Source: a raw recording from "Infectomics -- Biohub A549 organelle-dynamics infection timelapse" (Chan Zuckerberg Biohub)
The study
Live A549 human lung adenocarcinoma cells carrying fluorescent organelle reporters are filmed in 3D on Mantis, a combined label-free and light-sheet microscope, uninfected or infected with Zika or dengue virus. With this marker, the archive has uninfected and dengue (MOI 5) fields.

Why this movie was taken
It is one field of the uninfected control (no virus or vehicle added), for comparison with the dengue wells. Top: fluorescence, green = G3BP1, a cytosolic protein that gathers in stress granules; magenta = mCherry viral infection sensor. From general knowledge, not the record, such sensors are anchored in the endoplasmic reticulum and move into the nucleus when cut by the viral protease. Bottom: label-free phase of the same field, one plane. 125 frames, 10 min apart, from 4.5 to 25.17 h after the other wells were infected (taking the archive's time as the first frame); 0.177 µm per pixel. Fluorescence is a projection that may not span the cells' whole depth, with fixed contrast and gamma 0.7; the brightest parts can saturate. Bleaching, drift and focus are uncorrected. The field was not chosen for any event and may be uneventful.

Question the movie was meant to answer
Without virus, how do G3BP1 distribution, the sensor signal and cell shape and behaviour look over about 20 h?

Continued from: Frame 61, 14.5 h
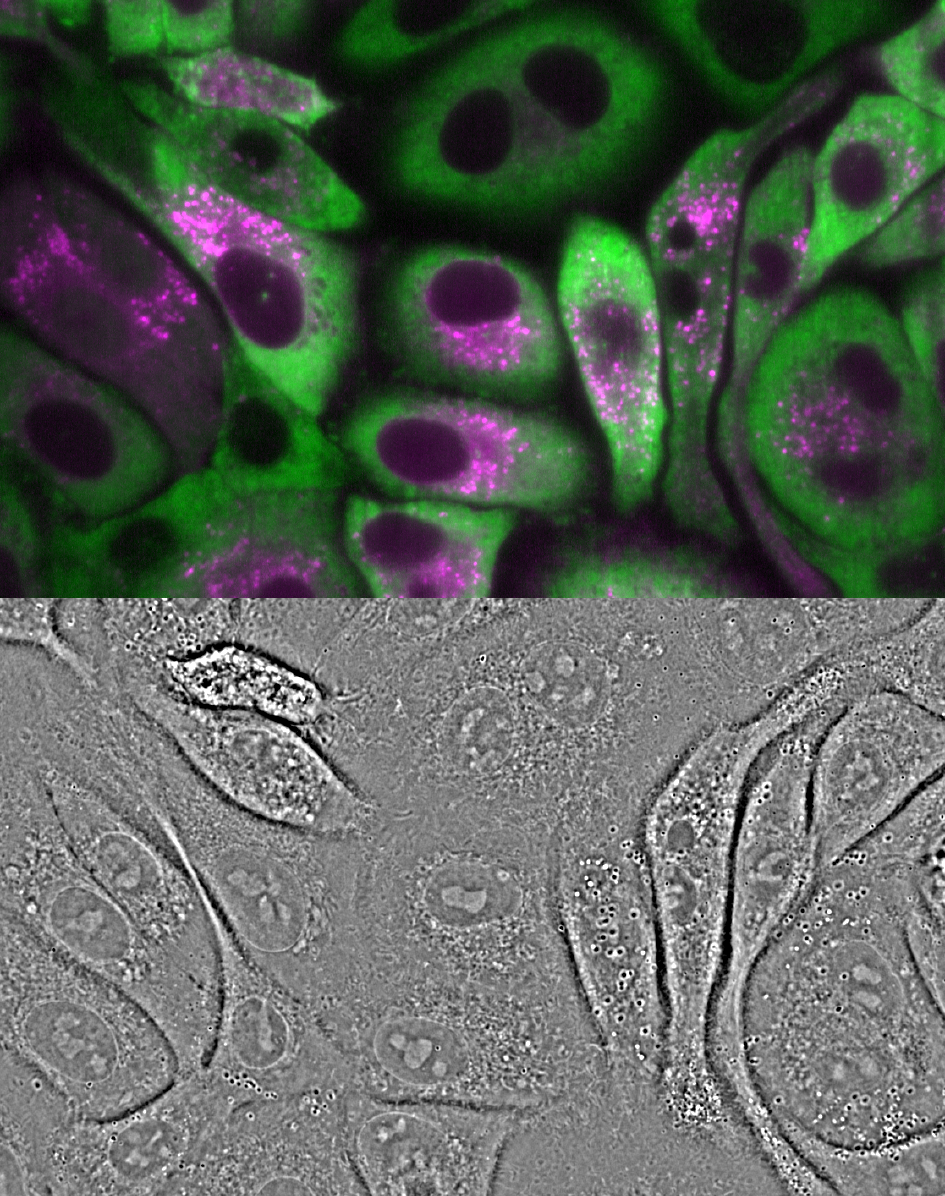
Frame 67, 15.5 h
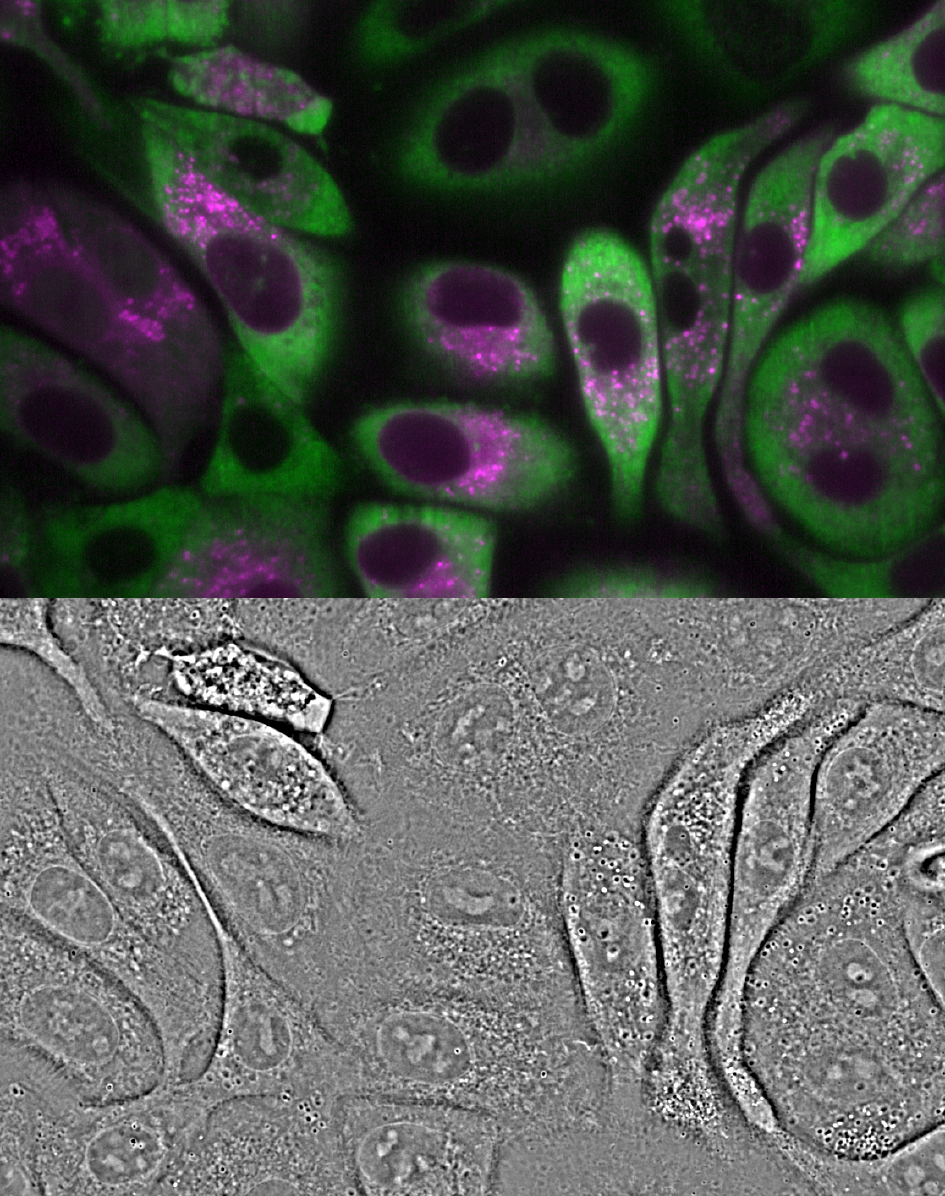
The spindle cell's partner loses its lower process again. The process reaches past the large binucleate cell through 15.3 h, but by 15.5 h it ends in a blunt knob with a faint strand beyond. The speed again suggests release of a tensioned adhesion, while the spindle cell's own foot holds.

The recovered upper-left cell extends a smooth, G3BP1-positive lobe at one end by 15.5 h, with fine processes still attached. The lobe is free of granules, so it may be a lamella or a large bleb. Either way the cell still encloses its cytosol, although its interior remains coarse and its nucleus hidden.

The vesicle-laden cell rounds its upper end and narrows its lower end into a neck, as sensor puncta redistribute around and below the nucleus. Its nucleus looks sharper at 15.5 h, as do those of the binucleate cell, probably because the fluorescence samples a different depth. That cell's droplets now gather along its lower rim.

G3BP1 stays diffuse elsewhere, without convincing new stress granules, and nuclear mCherry shows no sustained rise.

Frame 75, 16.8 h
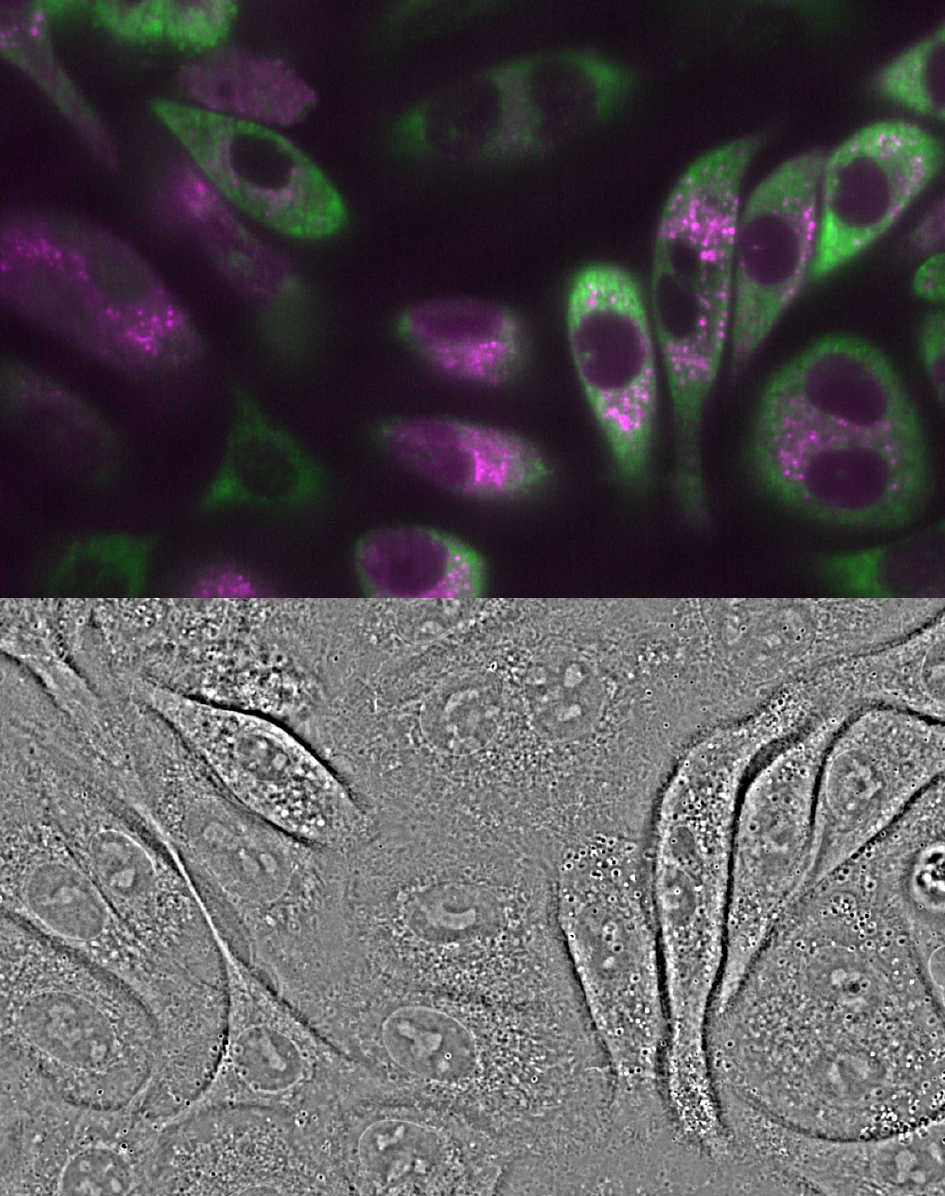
The upper-left cell probably dies by membrane rupture, while its neighbours keep their shape cycles. Through 16.5 h it still has a border and a G3BP1-positive lobe, although clear rounded blebs swell around it from about 15.8 h. Between 16.5 and 16.7 h the border vanishes, leaving a flat granular patch, and G3BP1 in the lobe falls by about half, close to the level around it, while neighbouring cells keep theirs. Sudden loss of a cytosolic protein after swelling fits lytic death.

The spindle cell's partner draws its knobbed lower process steadily upward, and by 16.8 h it ends in a smooth taper; slow retraction follows the earlier abrupt release. The spindle cell's foot narrows but holds. Few of the vesicle-laden cell's large vesicles remain.

At 16.8 h G3BP1 and sensor fade in flat cells while phase shows their nuclei and nucleoli intact. Thicker cells stay bright, so the fluorescence probably samples a higher plane, and this is not G3BP1 loss. The mCherry baseline also steps up at 16.5 h, in empty areas too, so the more prominent haze over nuclei is not sensor activation. No convincing stress granules appear.

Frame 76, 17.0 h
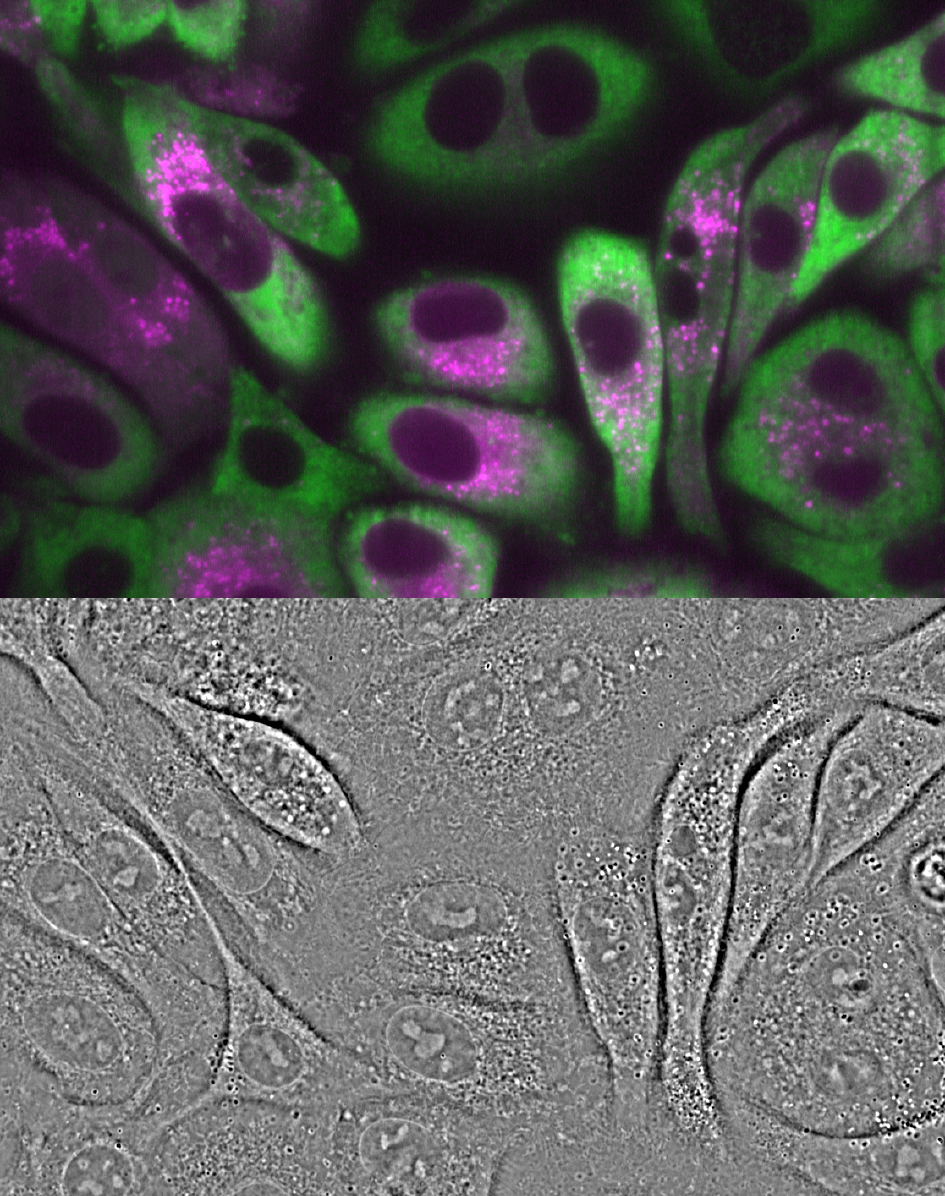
The flat cells never lost their G3BP1. Ten minutes later it again fills their cytoplasm smoothly around sharply excluded nuclei, including the upper binucleate cell, while phase shows almost no change in shape. Protein synthesis could not do this so fast across so many cells, so the 16.8 h fade was a sampling-depth effect. With cytoplasm visible again, no stress granules appear. G3BP1-poor patches at one end of the elongated left cell are probably organelles excluding the protein.

The central cells keep sensor puncta on one side of the nucleus, one clustered against a nuclear indentation, as expected of endolysosomes gathered near the centrosome. Their nuclei keep an even mCherry haze, whereas poorly sensor-labelled cells have dark nuclei, so the haze probably follows expression rather than cleavage.

The ruptured upper-left cell does not regain G3BP1 as its neighbours do, and only a faint mCherry patch marks it. Its loss began before the 16.8 h fade and outlasts it, so it is real and supports death.

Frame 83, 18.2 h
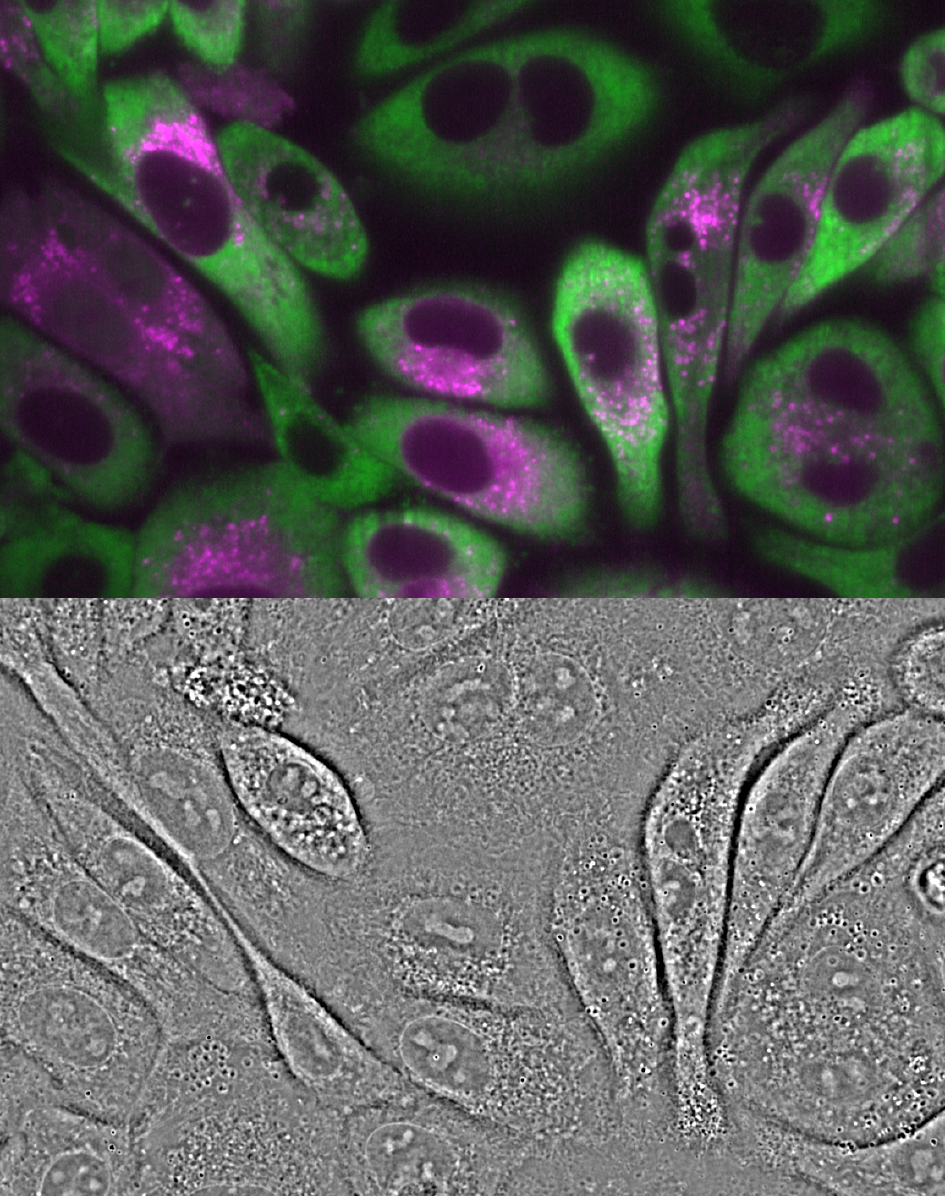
One cell is probably passing through mitosis at the right field edge. It is tapered, with a G3BP1-excluding nucleus, at 17.3 h. By 17.5 h it has rounded amid retraction fibres and G3BP1 fills the former nuclear area; by 18.0 h a small G3BP1-poor nucleus has re-formed. No chromosome plate is seen, and any sister would lie outside the field.

Other cells are letting go at one end and repolarising. The triangular, G3BP1-positive cell left of the central pair loses its lower side corner by about 17.5 h, then shifts toward the pair, drawing a long thin tail behind it. Its nucleus narrows along the same axis, as expected when lateral tension squeezes a slim, migrating cell. The spindle cell's partner extends its upper process into the space left by the rounded cell.

The cell below the collapsed one withdraws its tapered end into a smooth oval. The ruptured remnant condenses into a coarse mass, keeping mCherry but not G3BP1, which further supports death with cytosol loss.

Elsewhere G3BP1 stays diffuse, and nuclear mCherry shows no clear rise.

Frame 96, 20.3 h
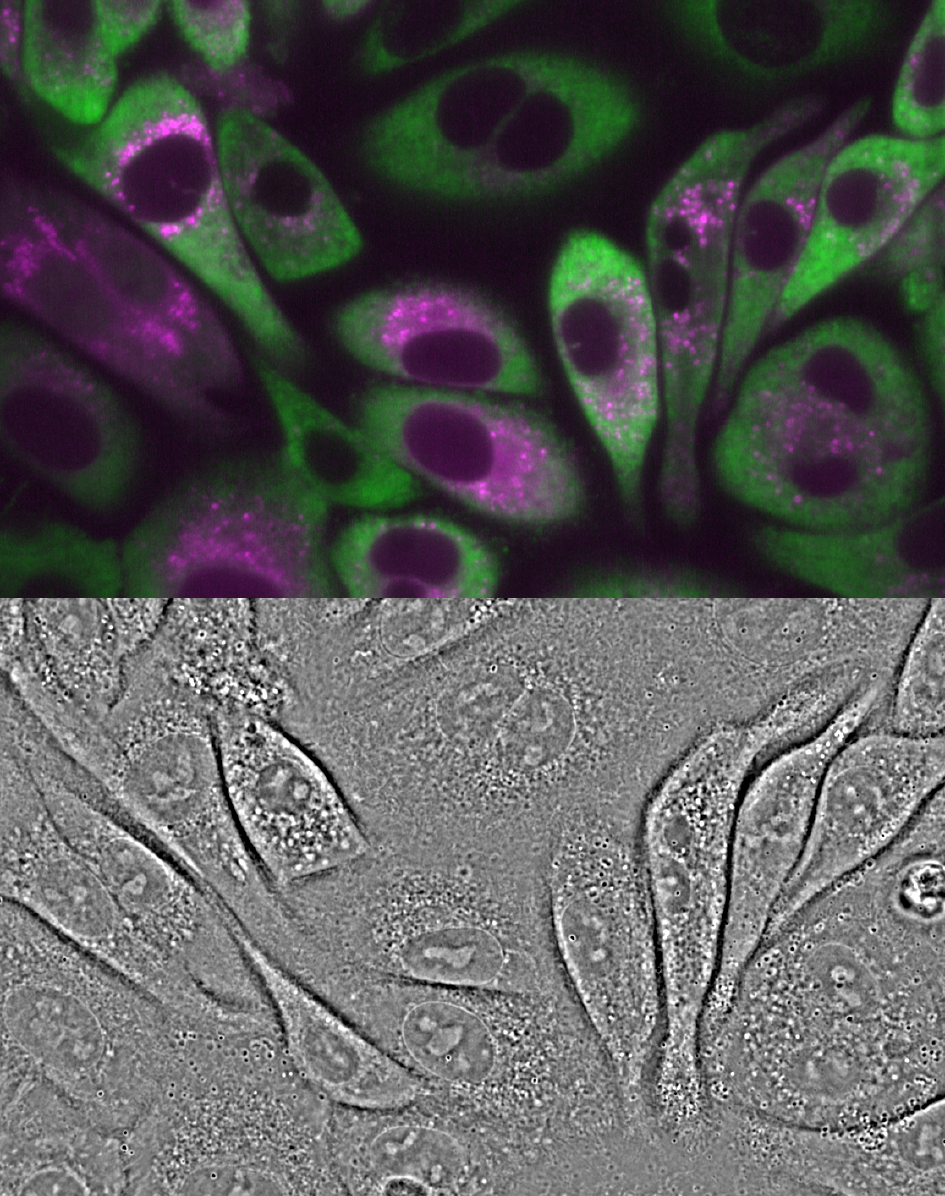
The upper cell of the central pair turns its internal polarity around while its outline changes little. Its sensor cluster sits on the side facing its partner at 18.2 h, swings round one end of the nucleus by 18.8 h, and lies on the opposite side by 20.0 h. The nucleus turns with it, its flattened or indented side following the cluster, and shifts toward the partner. The turn has the same sense as the one this cell made between 4.5 and 7 h, after about nine quiet hours, and brings the cluster back near its starting side. This suggests that nucleus, centrosome and endolysosomes rotate as one, probably through dynein pulling on microtubules, though neither is labelled. The partner's cluster changes little, so the cue is probably local to this cell.

The rounded cell at the right edge respreads around a nucleus that enlarges steadily through 20.0 h, as expected of a new daughter after mitosis. The oval cell below the collapsed one regains a straight edge between two corners at 20.3 h, while the dead remnant loosens into scattered granules and its mCherry dims.

G3BP1 stays diffuse, and nuclear mCherry shows no sustained rise.

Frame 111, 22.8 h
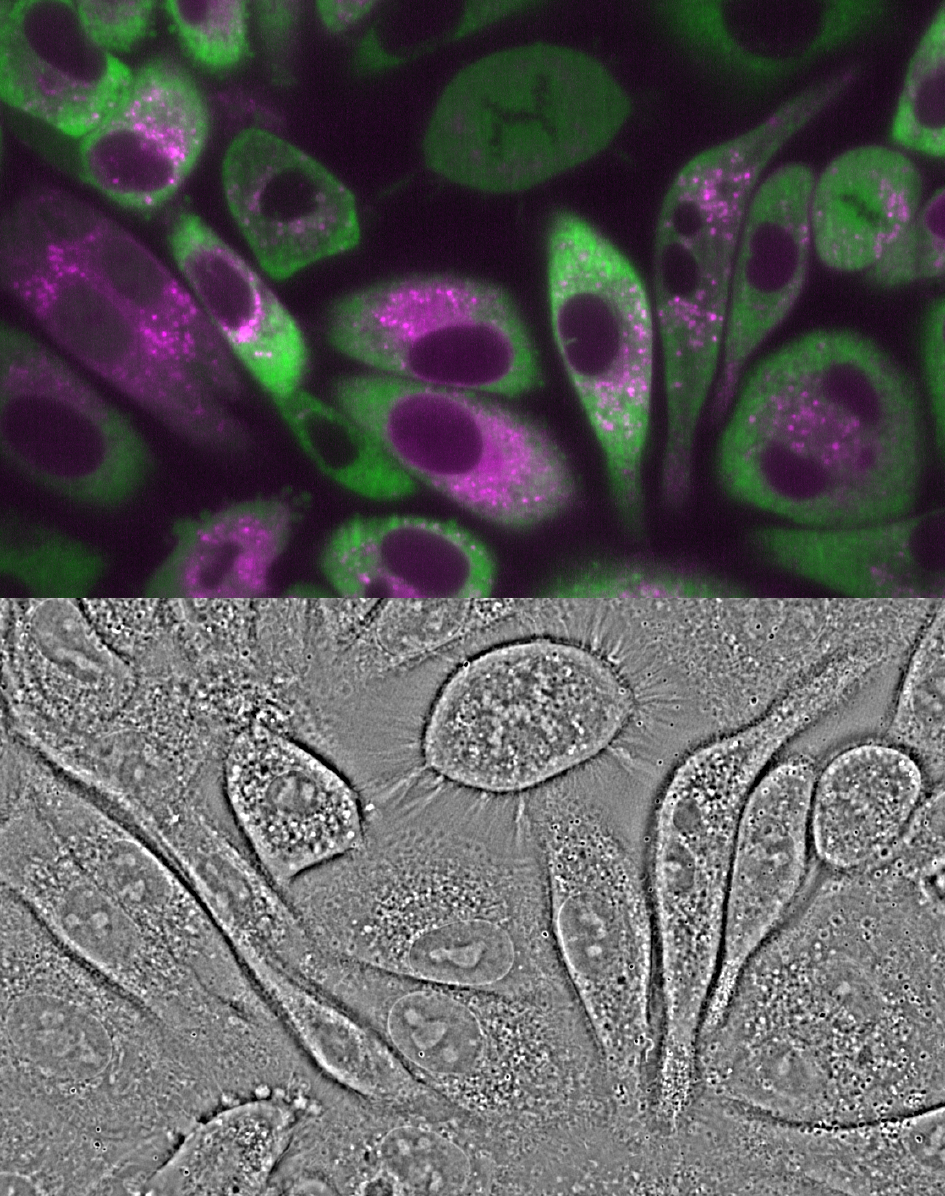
Several cells are in mitosis, and G3BP1 reveals their chromosomes by exclusion. The elongated cell beside the oval one goes first. Its nucleus looks cleft at 20.8 h; by 21.0 h G3BP1 has flooded the former nuclear area around a darker central band, probably a metaphase plate, with sensor puncta toward both ends. By 21.3 h it has split into two rounded daughters, whose small nuclei re-form and enlarge.

The upper binucleate cell loses its nuclear borders between 22.0 and 22.2 h and rounds at once, anchored by retraction fibres. Both nuclei pool their chromosomes into one branched plate, still present at 22.8 h. This suggests a multipolar spindle, probably built by extra centrosomes, which would delay anaphase. Near the right edge, another cell rounds by 22.7 h with a band-like plate.

The lower-left cell also divides. It rounds on retraction fibres by 22.3 h, G3BP1 surrounds a dark chromosome band at 22.7 h, and at 22.8 h it blebs and elongates around a small re-forming nucleus, as at cytokinesis. Much of it, including the sister, lies outside the field.

No stress granules accompany mitosis. The new daughters' nuclei carry a faint mCherry haze, within the uninfected range.

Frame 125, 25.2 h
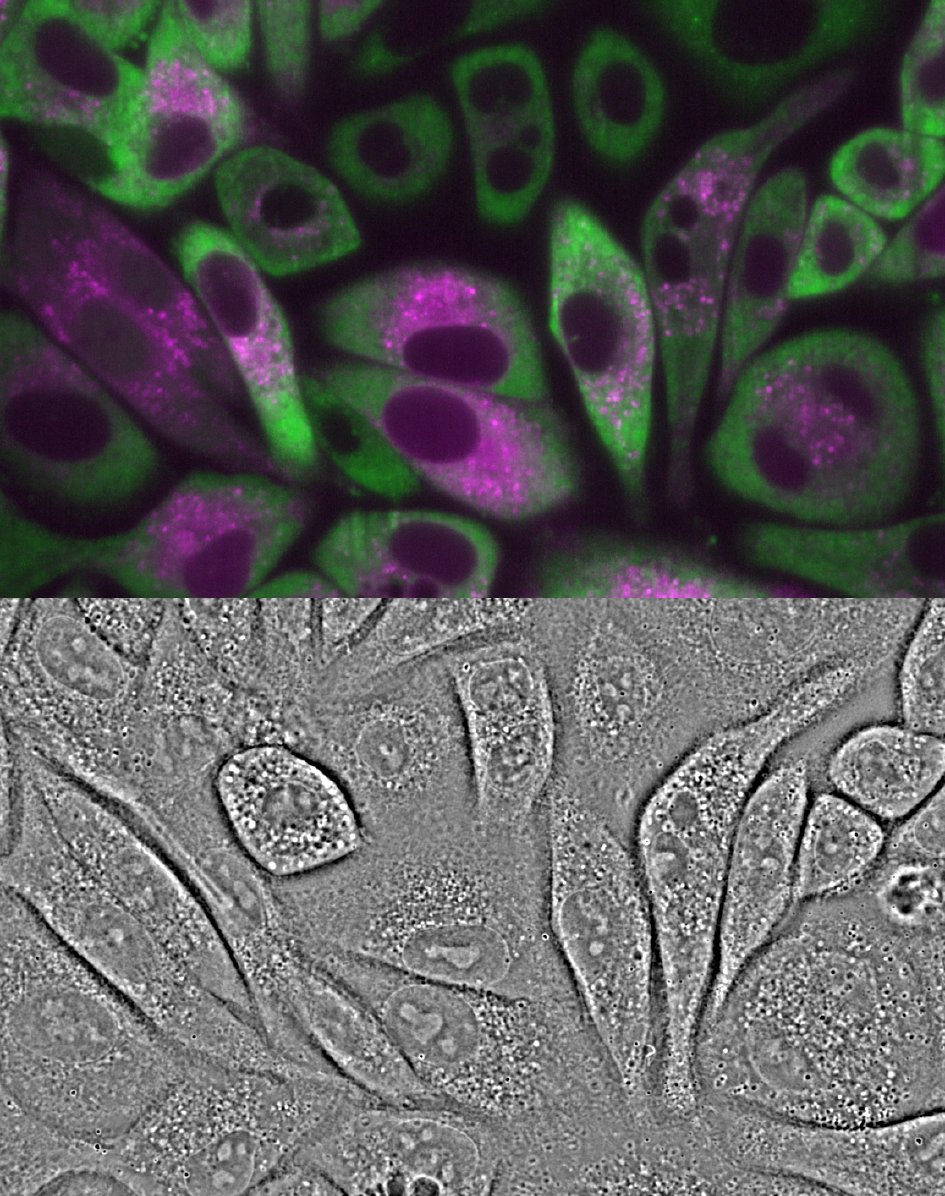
The upper binucleate cell completes a multipolar division. Its branched plate is gone by 23.0 h, about 50 minutes after rounding, and four separate chromosome masses appear in one ragged, blebbing outline: one at each end and two in the middle. Furrows then cut off only the two ends, so by 23.2 h there are three bodies, and they smooth and spread by 23.7 h. Four chromosome sets, as from a tetrapolar spindle, therefore entered three cells, because no furrow parted the middle two. The middle cell keeps two main nuclear areas, the lower one lobed or with a micronucleus, and nucleoli are visible by 25.2 h. Chromosome shares are probably unequal.

The band-plate cell near the right edge divides normally: two daughters by 23.0 h, about 20 minutes after rounding, with nuclei that exclude G3BP1 and enlarge through 25.2 h. The compact, phase-bright body nearby is the dead remnant present since the start, now barely fluorescent.

The lower-left daughter loses its blebs by 23.0 h and spreads around an enlarging nucleus. Its nuclear mCherry accompanies strong cytoplasmic sensor.

The field thus ends with cells dividing and reshaping, G3BP1 diffuse, and no convincing stress granules or sustained sensor activation.

